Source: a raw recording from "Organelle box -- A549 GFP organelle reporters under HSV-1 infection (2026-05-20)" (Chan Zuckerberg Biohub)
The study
Live human lung adenocarcinoma cells (A549), each well carrying one of eight GFP-tagged organelle markers, were left uninfected or given mCherry-tagged herpes simplex virus 1 at MOI 3 and imaged every 3 h by spinning-disk confocal. The collection pairs organelle, label-free, virus and nuclear signals in the same cells.

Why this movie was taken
It is one of 9 uninfected control fields (well D5) for the RAB11A marker, to be compared with 16 infected fields (well C5). No virus was added here. Top left: GFP-RAB11A (recycling endosomes), a maximum projection that may not span the full cell depth. Top right: label-free phase reconstructed from brightfield, one plane. Bottom left: the virus's mCherry channel, which would fill infected cells, one plane. Bottom right: Hoechst (DNA), one plane. There are 8 frames, at 0, 3, 6, 9, 12, 15, 18 and 21 h after virus was added to the infected wells; 0.349 µm per pixel. Contrast is fixed, fluorescence has gamma 0.7 and bright parts can saturate. Bleaching, drift and focus are uncorrected. Cells can move, divide or detach unseen between frames; fields of one well may overlap.

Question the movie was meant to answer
Without virus, do the RAB11A signal, cell shape and number, nuclei and mCherry channel change over 21 h, and if so how?

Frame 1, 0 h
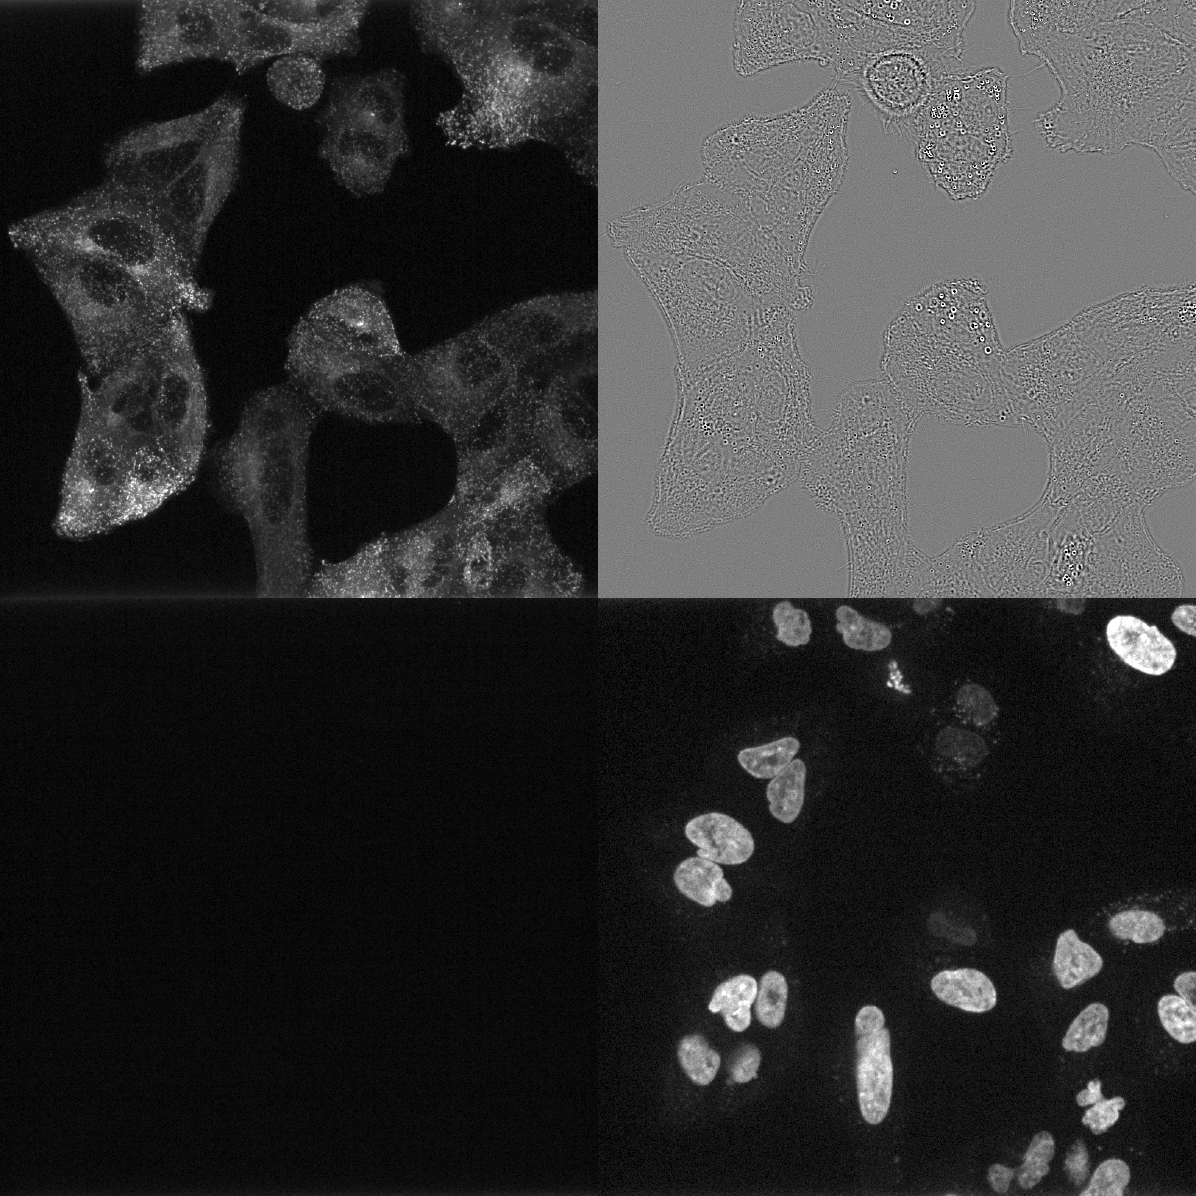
These A549 cells, an alveolar epithelial tumour line, are recycling membrane through RAB11A endosomes. In other cells this GTPase, when GTP-bound, recruits motor adaptors and tethering factors that carry internalised receptors and adhesion proteins back to the surface; the GDP-bound form is held in the cytosol. Both pools are probably present here, as GFP-RAB11A puncta over a diffuse haze that leaves nuclei dark. Puncta gather near some nuclei, where the recycling compartment usually sits, and crowd against some free edges, perhaps feeding membrane to protrusions. Expression differs between cells.

The cells form spread, adherent islands with open substrate between them, so they have room to move and divide. One rounded cell near the top, tethered by fine retraction fibres, holds compact, bright DNA and dispersed RAB11A puncta: probably mitotic, though early apoptosis would also condense chromatin. Most other nuclei are smooth interphase ovals, some lobed, as is common in this aneuploid line. Two neighbouring cell areas rich in refractile vesicles, probably lipid droplets or vacuoles, have faint nuclei, which may be poorly stained or out of plane.

The mCherry channel is empty, as expected without virus. The next 21 h test how far growth, movement and imaging alone alter these features, the baseline for judging infection.

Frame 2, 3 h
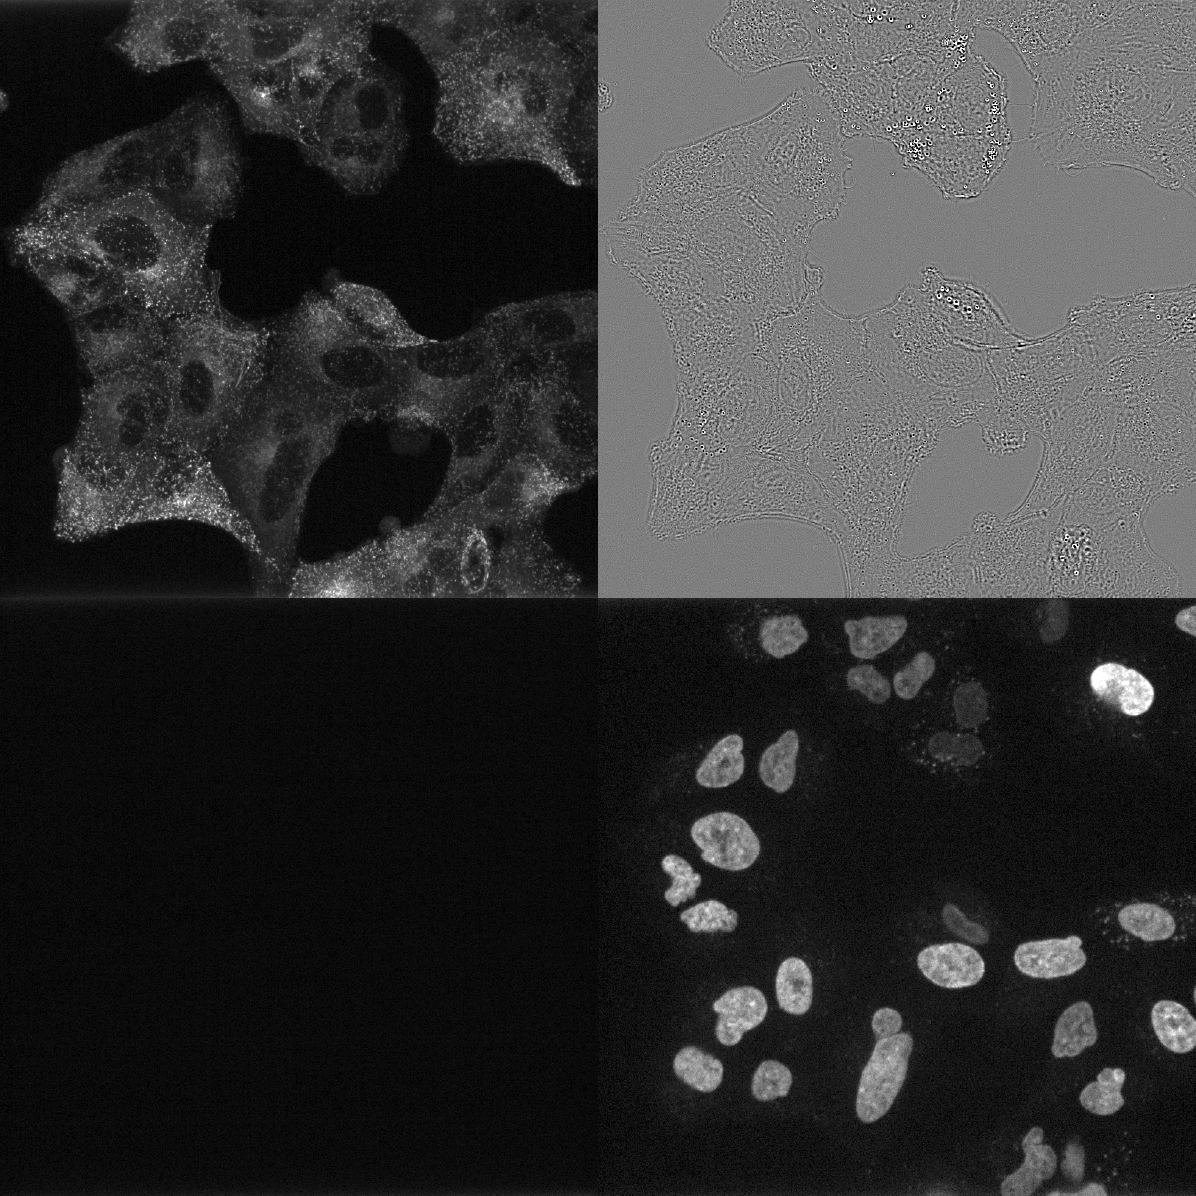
The uninfected cells are cycling and spreading. The rounded cell near the top has divided: two small nuclei now lie where its compact DNA was, and the flattened daughters have joined the upper island. This settles my earlier doubt in favour of mitosis. RAB11A puncta, dispersed while the cell was round, now include bright clusters near the daughter nuclei, probably as the recycling compartment reassembles around the centrosome. In the left island, two small, crumpled nuclei replace a lobed one, suggesting a second division, with chromatin still decondensing.

Cells have also crawled into open substrate, joining the left and central islands. RAB11A puncta remain dense along the lower free margin, consistent with membrane delivery there, though thicker cytoplasm could contribute. By contrast, a vesicle-rich cell on the upper edge of the central island has drawn in to a narrow spindle; its brighter, denser RAB11A signal may simply reflect compaction.

The two faint nuclei at the top persist in attached, vesicle-rich cytoplasm. A thin line now runs between them in phase, so they may belong to two abutting cells; weak staining there does not yet signal death. The mCherry channel remains empty.

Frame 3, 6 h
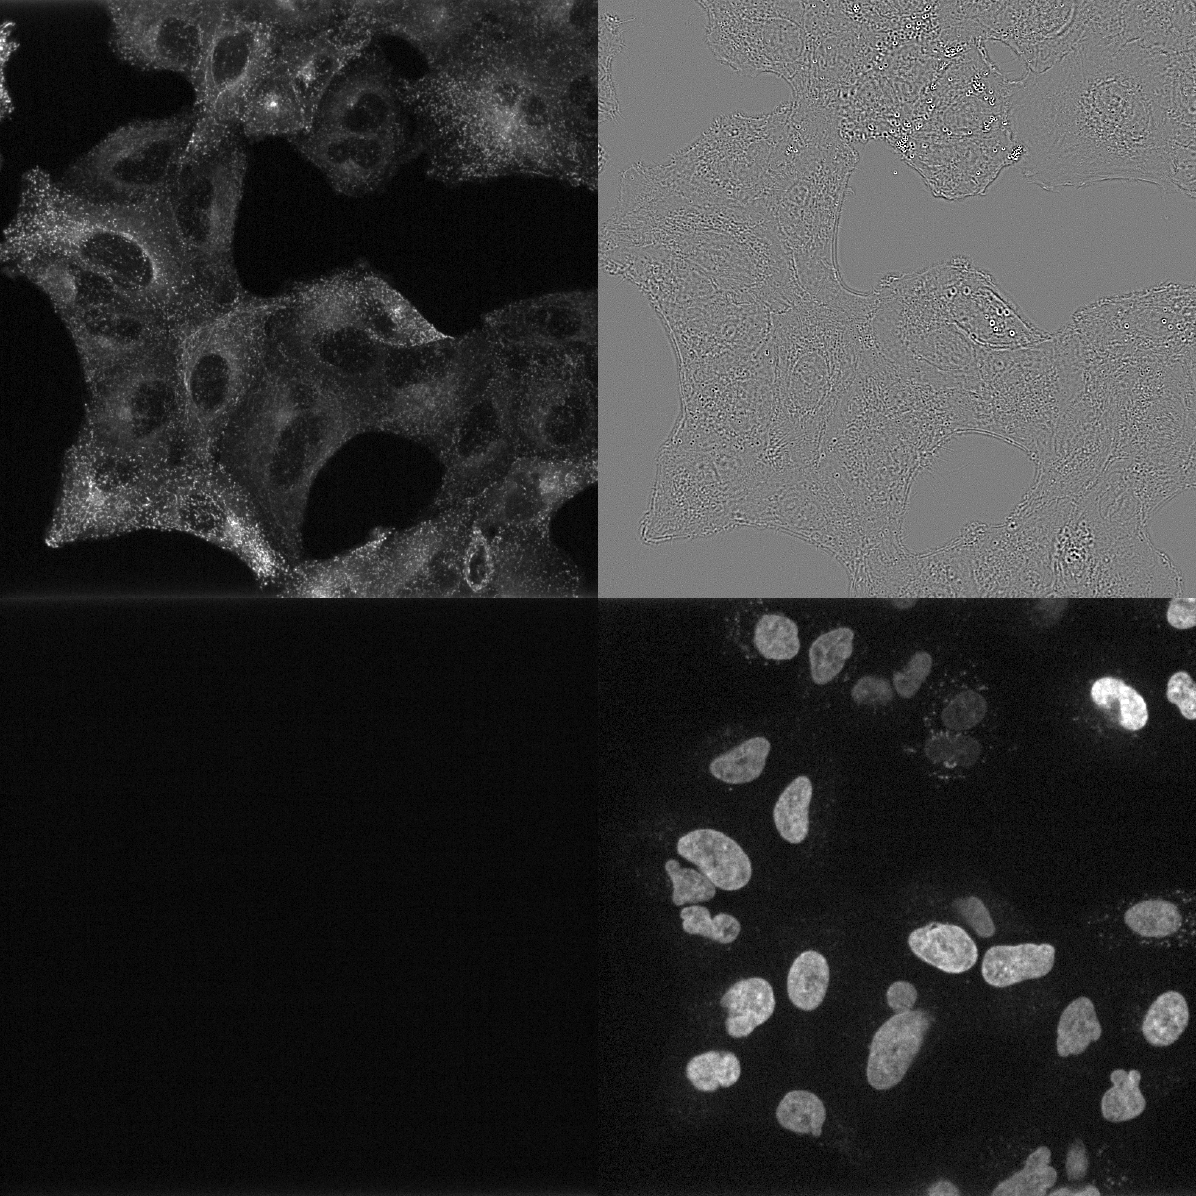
The uninfected cells are closing gaps by spreading and crawling, with no newly rounded mitotic cell in view; they now cover about 73% of the field, against 60% at the start. The upper island has joined the left and right ones, leaving only a small hole at the right-hand junction. Cells bordering open substrate now share smooth, concave margins, probably held under tension by actomyosin cables, as in other epithelia. The cell along the lower margin has carried its nucleus about 15 µm along that margin, toward the central island, with RAB11A puncta crowded ahead of it. That fits recycling toward a leading edge, but does not prove it.

The central vesicle-rich cell has broadened from its narrow spindle and its RAB11A signal is a little less concentrated, which fits compaction as the cause of its earlier brightness. The upper daughters keep a compact RAB11A focus, and the left pair's chromatin looks smoother while the nuclei stay lobed, consistent with continuing interphase recovery.

Faint nuclei persist, surrounded by Hoechst specks that probably mark dye in vesicles. The mCherry channel remains empty.

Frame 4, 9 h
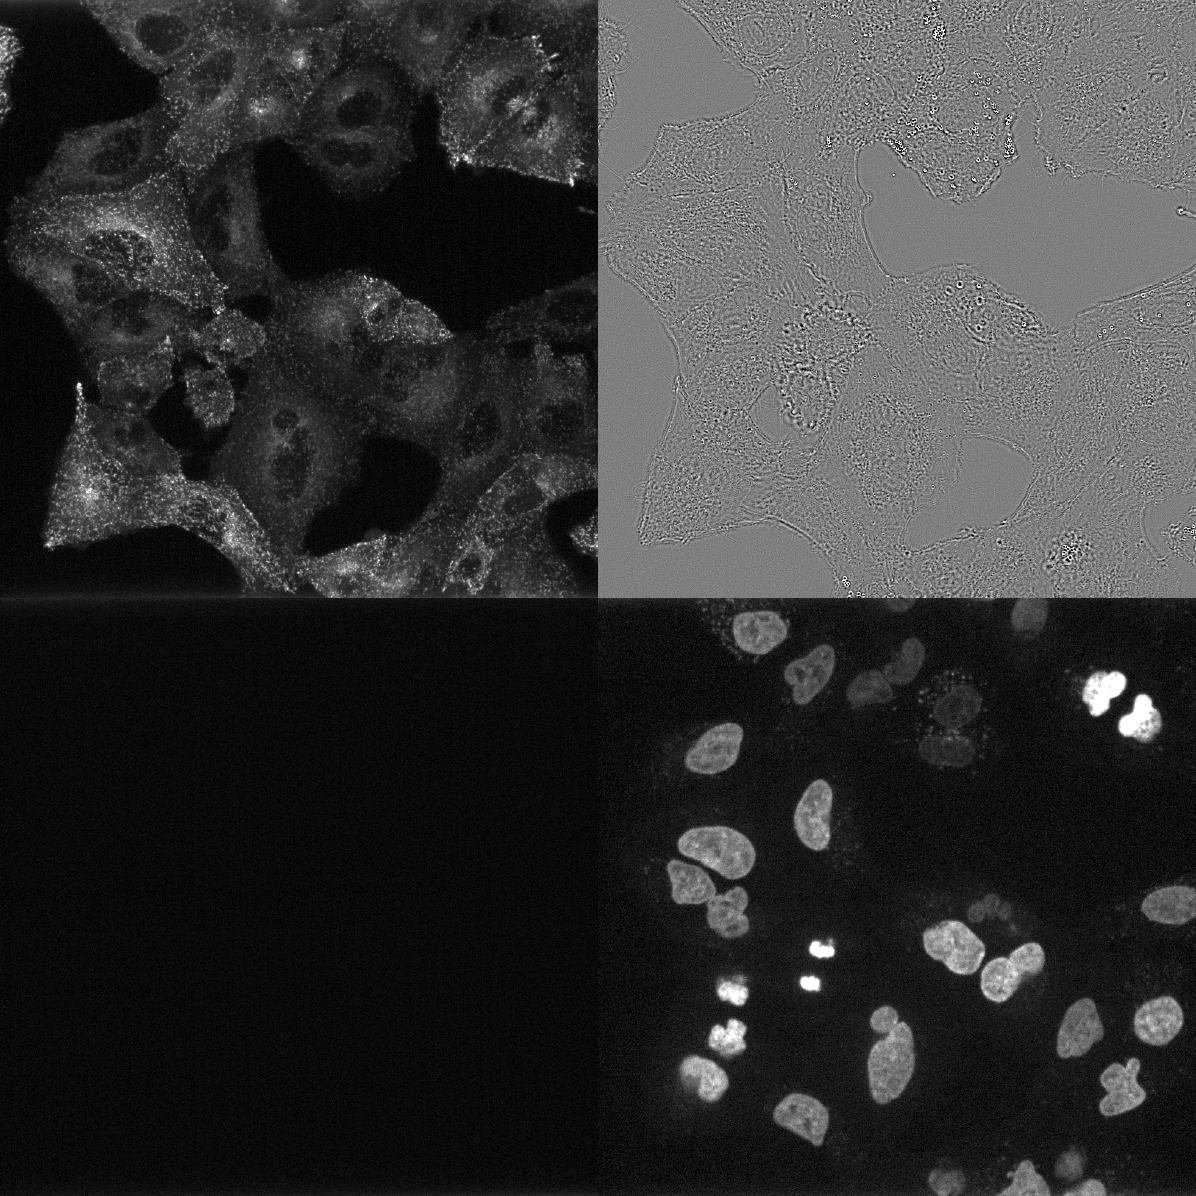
The uninfected cells have entered a burst of division, which shows they remain viable under imaging. In the left-central island, a cell with a smooth oval nucleus has become two rounded bodies, each holding compact, bright chromatin: late anaphase or telophase. Their RAB11A puncta are mostly dispersed; in other cells RAB11 endosomes also supply membrane for abscission, which cannot be judged here. Beside them, two small, crumpled nuclei replace a lobed one, probably daughters further into chromatin decondensation. At upper right, two intensely stained nuclei now share the area of one, probably another division, though an incoming neighbour is possible. RAB11A clusters lie between them.

Rounding has opened a small gap beside the telophase pair, and the upper-right junction has reopened, so closure is reversible; the lower hole keeps shrinking.

The central vesicle-rich cell's single faint nucleus now appears as several small bodies, and its RAB11A signal is split into two lobes. Nuclei re-forming after an unseen division would explain both; deep lobing or fragmentation are alternatives. The cell remains attached, so death is not established. The mCherry channel remains empty.

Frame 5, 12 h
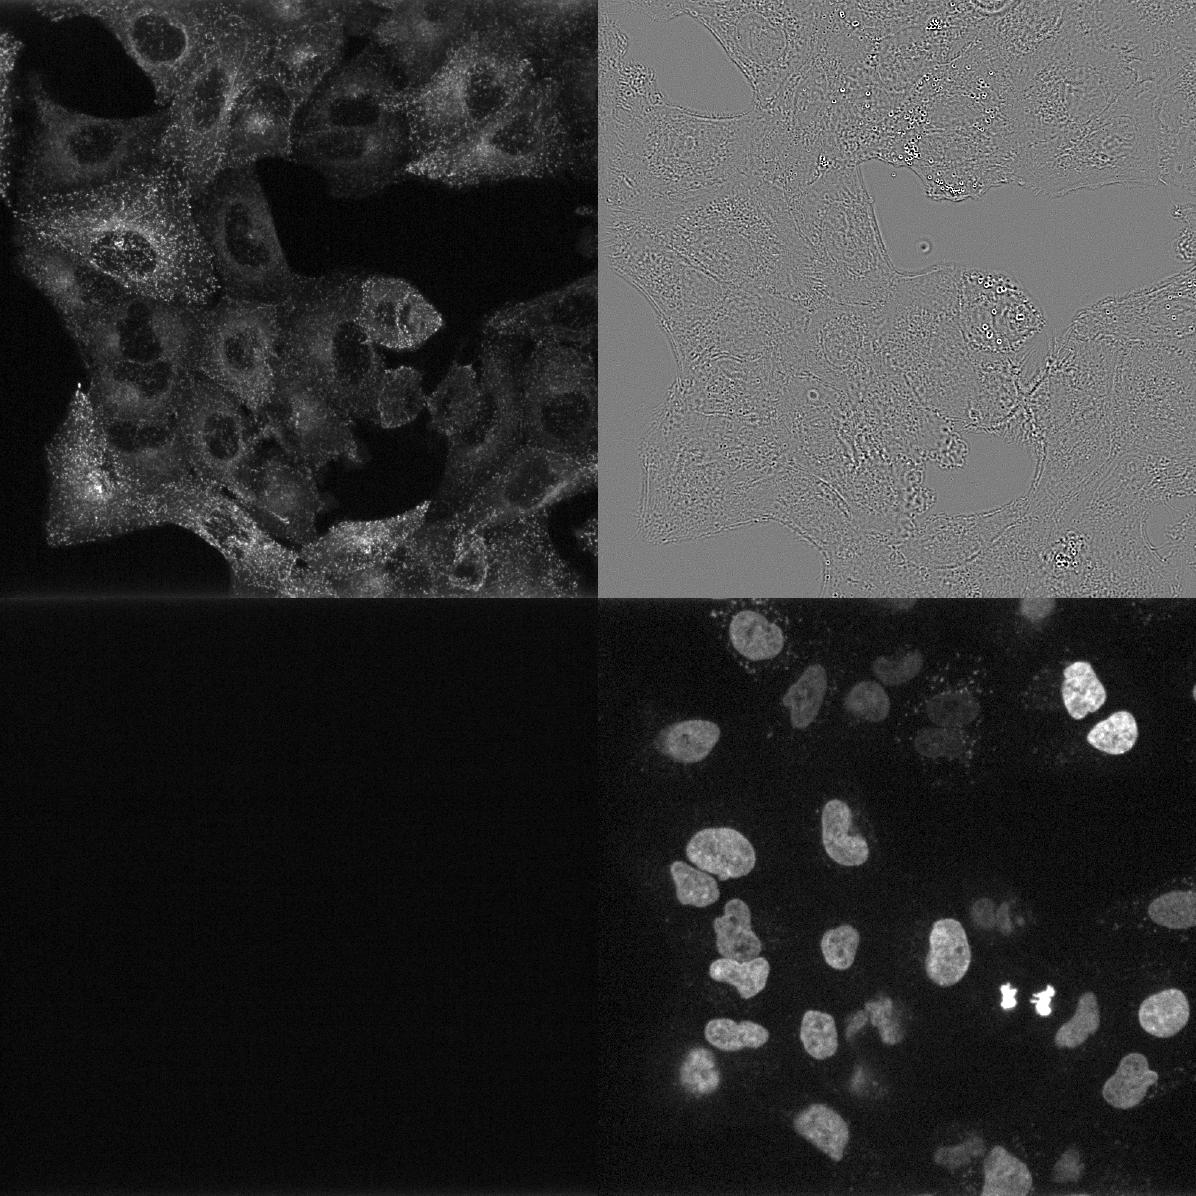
The uninfected cells are still dividing: one set of divisions is finishing and another has begun. The 9 h telophase pair has become two spread cells with small, smooth nuclei set farther apart, and their flattening has closed the gap beside them. The upper-right pair's chromatin has smoothed and its Hoechst signal dimmed, supporting my tentative reading of division followed by decondensation. RAB11A puncta now surround both nuclei.

Next to the lower hole, a cell that probably held the bilobed nucleus is in late anaphase or telophase. Two compact chromatin masses lie in rounded bodies with retraction fibres, which preserve anchorage for re-spreading. On the other side of the hole, blurred, lobed nuclear masses replace a large nucleus with a satellite; division out of plane is likely, but fragmentation is possible.

Crawling has sealed the upper-right junction, while the lower hole persists, reshaped as neighbours round. The central vesicle-rich cell has contracted again and now shows two faint nuclear bodies, with RAB11A-lined margins between them. That favours a recent division over nuclear fragmentation, although one binucleate cell is not excluded. The mCherry channel remains empty.

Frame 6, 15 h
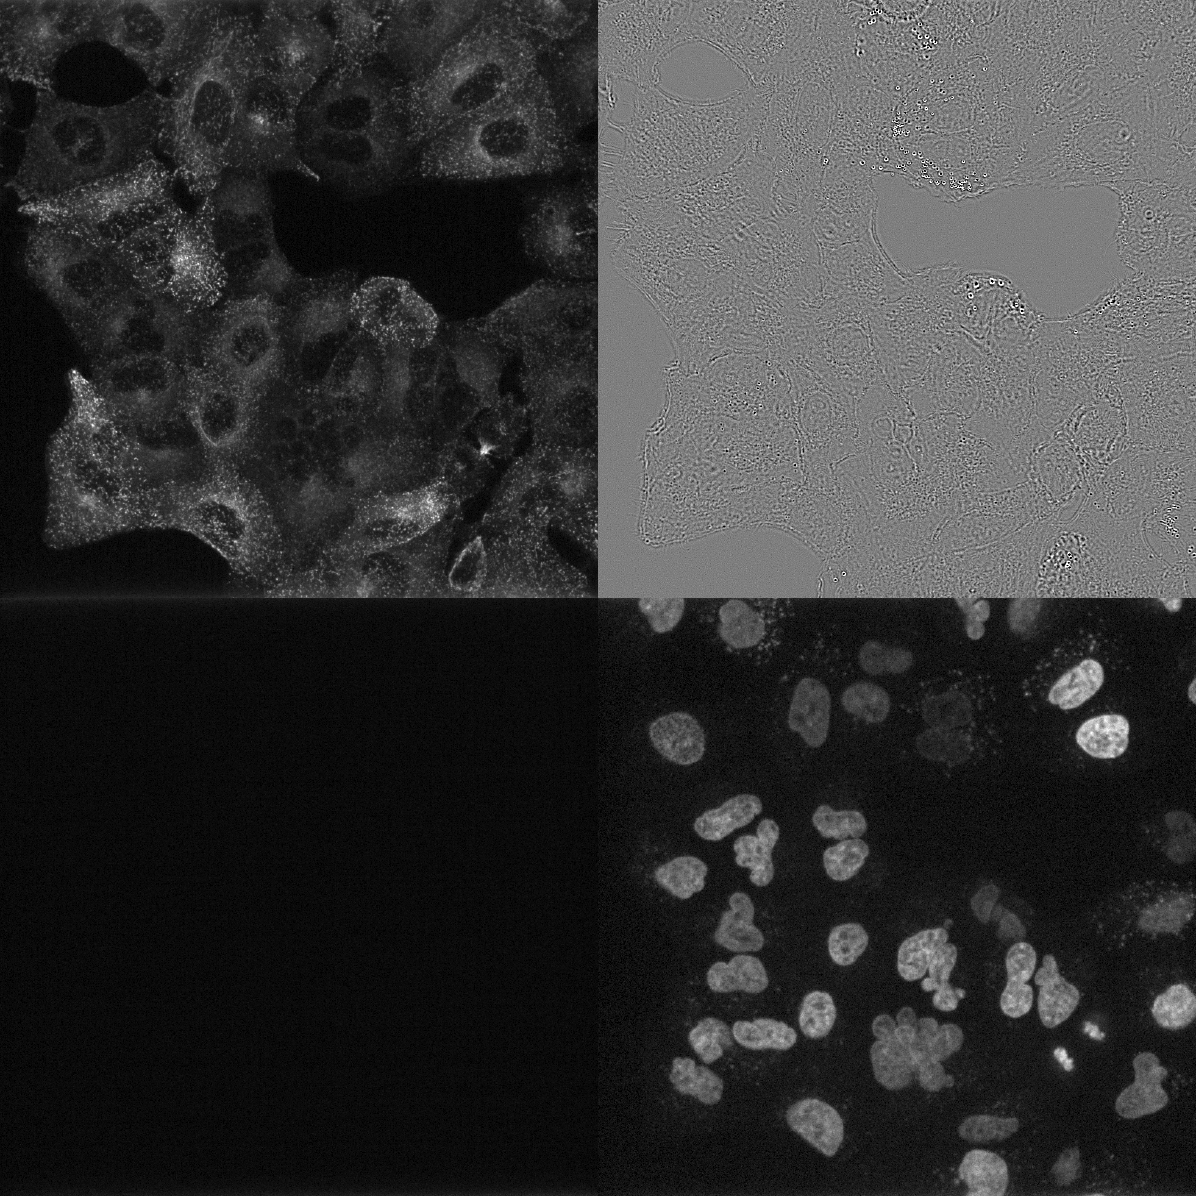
The uninfected cells divide widely in this interval, but not every mitosis ends normally. The 12 h telophase cell has probably yielded the two lobed, decondensed nuclei now near its former position. Just below, another cell is in late division: a bright RAB11A focus lies between its two compact chromatin masses, where the furrow or midbody should be, consistent with recycling endosomes supplying membrane for abscission.

Four more cells have probably divided unseen. The bright RAB11A cell at left now has two smaller nuclei and two adjoining cells carry strong signal, as expected if the marker is inherited; a kidney-shaped nucleus nearby has become two, and so has the nucleus of the bright RAB11A cell at the lower-left edge. In the central island, lobed nuclear bodies replace a smooth oval, a division with misshapen products.

The blurred masses I read as likely division now appear as one large, many-lobed nucleus in a flattened cell. Mitotic slippage is the likelier route, because in other cells it yields single misshapen nuclei whereas failed cytokinesis leaves two (PMC13672370); Hoechst or light stress might contribute.

Spreading has sealed the lower hole, leaving slits beside the dividing pair, while cells entering from the right narrow the upper gap. The mCherry channel remains empty.

